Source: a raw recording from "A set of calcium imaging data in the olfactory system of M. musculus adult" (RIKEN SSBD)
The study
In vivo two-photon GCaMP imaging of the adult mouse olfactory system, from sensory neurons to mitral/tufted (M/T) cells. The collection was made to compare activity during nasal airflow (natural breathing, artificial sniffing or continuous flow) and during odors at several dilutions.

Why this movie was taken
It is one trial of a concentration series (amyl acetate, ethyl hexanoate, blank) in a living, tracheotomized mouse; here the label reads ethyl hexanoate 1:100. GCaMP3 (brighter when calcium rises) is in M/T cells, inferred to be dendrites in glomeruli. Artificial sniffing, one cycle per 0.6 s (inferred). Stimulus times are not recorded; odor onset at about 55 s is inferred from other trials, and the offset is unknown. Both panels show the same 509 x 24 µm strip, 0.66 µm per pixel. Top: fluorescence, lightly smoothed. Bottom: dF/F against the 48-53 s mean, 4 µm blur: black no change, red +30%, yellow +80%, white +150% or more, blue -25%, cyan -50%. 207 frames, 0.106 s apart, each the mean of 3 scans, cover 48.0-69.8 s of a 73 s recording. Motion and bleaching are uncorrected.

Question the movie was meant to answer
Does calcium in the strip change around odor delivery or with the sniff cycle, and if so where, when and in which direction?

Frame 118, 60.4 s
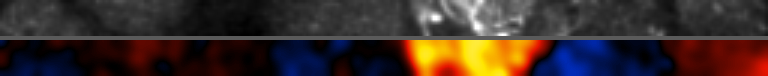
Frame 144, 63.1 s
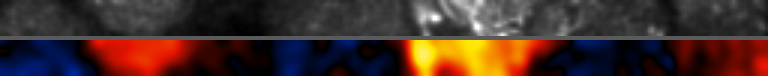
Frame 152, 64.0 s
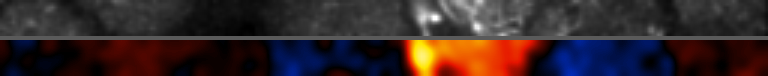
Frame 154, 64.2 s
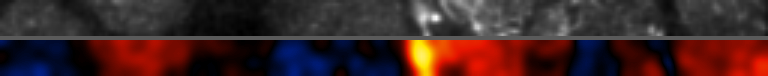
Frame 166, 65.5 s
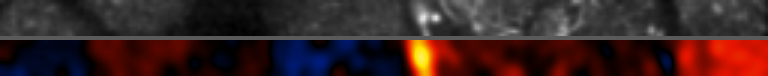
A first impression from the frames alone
A single process ramps up over seconds, ignores the sniff and outlasts both neighbouring tufts. Seen: the process emerges from about 58 s, reaches about 90% above its mean near 63.4 s, just as the second tuft starts to collapse, and fades to about 4% by 69.8 s. It has almost no 0.6 s rhythm, although the tuft within a few micrometres pulses every sniff. The notes report the same process in three other odor trials but not in the blank, with different timings, so it is probably odor-evoked. Known: GCaMP3 in the odor-driven tufts here clears within about a second, so indicator decay alone cannot explain the tail. Inference: one external tufted or M/T cell may integrate odor drive through a slow conductance (for example an mGluR1 current), a persistent plateau or gradual disinhibition. If the label is not exclusive to M/T cells, a slow glial or interneuron signal is also possible. The process could work as a seconds-long trace of the odor beside sniff-locked tufts.

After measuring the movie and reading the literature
Slow odor-evoked signal beside a silenced glomerulus
In one living mouse's smell centre, one small cell or branch between two odor-processing clusters brightened slowly over seconds in 4 of 4 odor trials and in 0 of 1 blank trial, without following the sniff rhythm, starting around or just after the time the cluster on one side shut down.

What cannot be tested here comes first: the cell's identity, the label's exclusivity, the odor offset and any cause.

The first reader saw a process between two odor-driven tufts that brightens slowly, lacks the sniff rhythm and outlasts both neighbours. The pixels confirm this in ethyl hexanoate 1:100. After a small step at 55 s it ramps from 58.0 s to about +200% at 63.9 s and is half down at 68.0 s, four seconds after the second tuft. Sniff modulation is about 0.03 dF/F, no more than before odor, against 0.18-0.20 in the second tuft; in 1:300 a little rhythm (0.049) remains. The structure is faintly visible at baseline, with a swelling 6-14 µm wide that tapers, so a small soma is possible.

It is not a focus or scatter artefact: the adjacent spot hardly moves, neighbours cannot rebuild it, and in 1:300 it peaks when both tufts are at or below baseline. Averaging three scans cannot create a ramp of seconds. The slow rise is present in 4 of 4 odor trials and absent in 1 of 1 blank. It does not always outlast both neighbours: in amyl acetate 1:2700 it falls while the second tuft still pulses.

Slow integration of odor drive fits poorly. In 1:300 both tufts are active from 55 s, yet the ramp waits until 61.2 s, when the near glomerulus falls silent (61.25 s). In the other three trials that glomerulus is silent by 56.7-57.1 s and the ramp follows by 0.8-1.1 s. In amyl acetate 1:2700 the glomerulus restarts at 63.0 s and the process then declines.

A causal link is not established. Of three trials in which the process falls, only one has the glomerulus recovering first; in both ethyl hexanoate trials the process falls first. The trial-swap rank is first of 24 in two time windows but fourth in a third, with other regions close behind. In 1:300 the second tuft collapses at nearly the same time. Release from the neighbour's inhibition is therefore a lead, and a shared dependence on odor concentration is at least as likely; strong odor is known to reduce some mitral/tufted glomeruli (PMC11908152).

Slow-rising, slow-decaying responses in mitral cells and glomerular interneurons are published, while tufted cells there are fast (PMC4219419). That makes the kinetics ordinary and argues against a typical external tufted cell. What remains as new is the onset timing against one neighbour, in one structure of one mouse. The source paper was not reached; only the record was read. A z-stack, stimulus times and repeated trials would decide it.

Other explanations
1. Common cause: effective odor concentration silences the near glomerulus (inhibition or receptor-neuron adaptation/block) and separately drives a slow cell. For: process falls before glomerular recovery in 2 of 3 trials; non-monotonic glomeruli are known (PMC11908152, opened). Against: nothing decisive. About 40%.
2. mGluR1 plateau or intrinsic integration in an external tufted cell (first reader). For: slow rise and decay. Against: the 6 s wait in Ehx 1:300; in PMC4219419 tufted cells are fast-phasic (over 70% peak within 3 s), mitral cells and glomerular interneurons are the slow ones. Receptor mechanism untested. About 10%.
3. Astrocyte or off-target interneuron. For: slow; 10-s odors evoke astrocyte calcium (Petzold 2008, as cited in PMC3578271). Against: label described as M/T; labelled glia responded weakly in PMC3578271, to 2-s odors only. Label not checkable here. About 15%, mostly interneuron.
4. Vessel dilation or focus bringing a process into view. Against: same place at baseline, adjacent spot stable, gap not displaced, 6 s delay in Ehx 1:300. No reference channel, so not fully closed. About 4%.
5. Scatter from the tufts: excluded as main cause; may explain the +0.2 step and residual rhythm.
6. Off response: offset unrecorded. Unlikely in three trials, where the ramp starts with the second tuft still driven; possible in Ehx 1:300. About 5%.
(Rivals overlap with the neuron-type reading; the numbers are not exclusive.)

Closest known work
Nearest: PMC4219419 (opened): with 15-s odors mitral cells and glomerular interneurons are heterogeneous, some rise slowly, decay slowly or keep increasing, only about 25% peak within 3 s; tufted cells are fast-phasic. Same: seconds-slow odor response in single elements. Left as new: the trial-by-trial timing of one such element against the silencing of an adjacent glomerulus, here in 4 trials only and unproven.
PMC11908152 (opened): non-monotonic and suppressed M/T glomeruli, modelled by inter- and intraglomerular inhibition. Same: strong odor reduces some glomeruli. Differs: glomerular averages, no slow single process.
PMC6397951 (opened): slow-rising glomerular signals in wide field, and JG cells without visible respiratory coupling. Differs: synapsin promoter, no link to neighbour silence in the passages read.
PMC3578271 (opened): juxtaglomerular ON, OFF and inhibited cells; glia mostly excluded. Differs: 2-s odors.
PMC6597857 (opened): prolonged M/T excitation often longer than 4 s. Differs: single inhalations.
PMC6620393 (opened): vasopressin tufted cells mainly inhibited by nerve input, needing disinhibition or another input; slice analogue only.
PMC3610170 (opened): no match in the passages read.

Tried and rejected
Rejected: focus/drift, bleed-through regression, vessel-gap shift and repeated frames, saturation. Second tuft's collapse as trigger: the ramp precedes its 50% fall by about 6 s in Ehx100 and 1.5-3 s in amyl acetate. Process causing the glomerulus's collapse: the glomerulus is past half its fall before the ramp in 4 of 4.
Came out against or unclear: trial-swap test weakens in another window and other regions come close; fall-versus-recovery order supports the link in 1 of 3; cross-correlation lags inconsistent (0 s in Ehx100 and Ehx300, 1.6 s in Aa2700, Aa300 uninterpretable).
Averaging and excerpting: frames are means of 3 scans (0.106 s) of a 3-fold enlarged, smoothed strip. This can hide fast events but cannot create a ramp of seconds, and the same frames show the sniff rhythm in neighbours. A single 24 µm strip hides the parent cell. The excerpt (48-69.8 s of 73) cuts off the decay in Aa300 and the end of Ehx300. First script failed on a missing module.

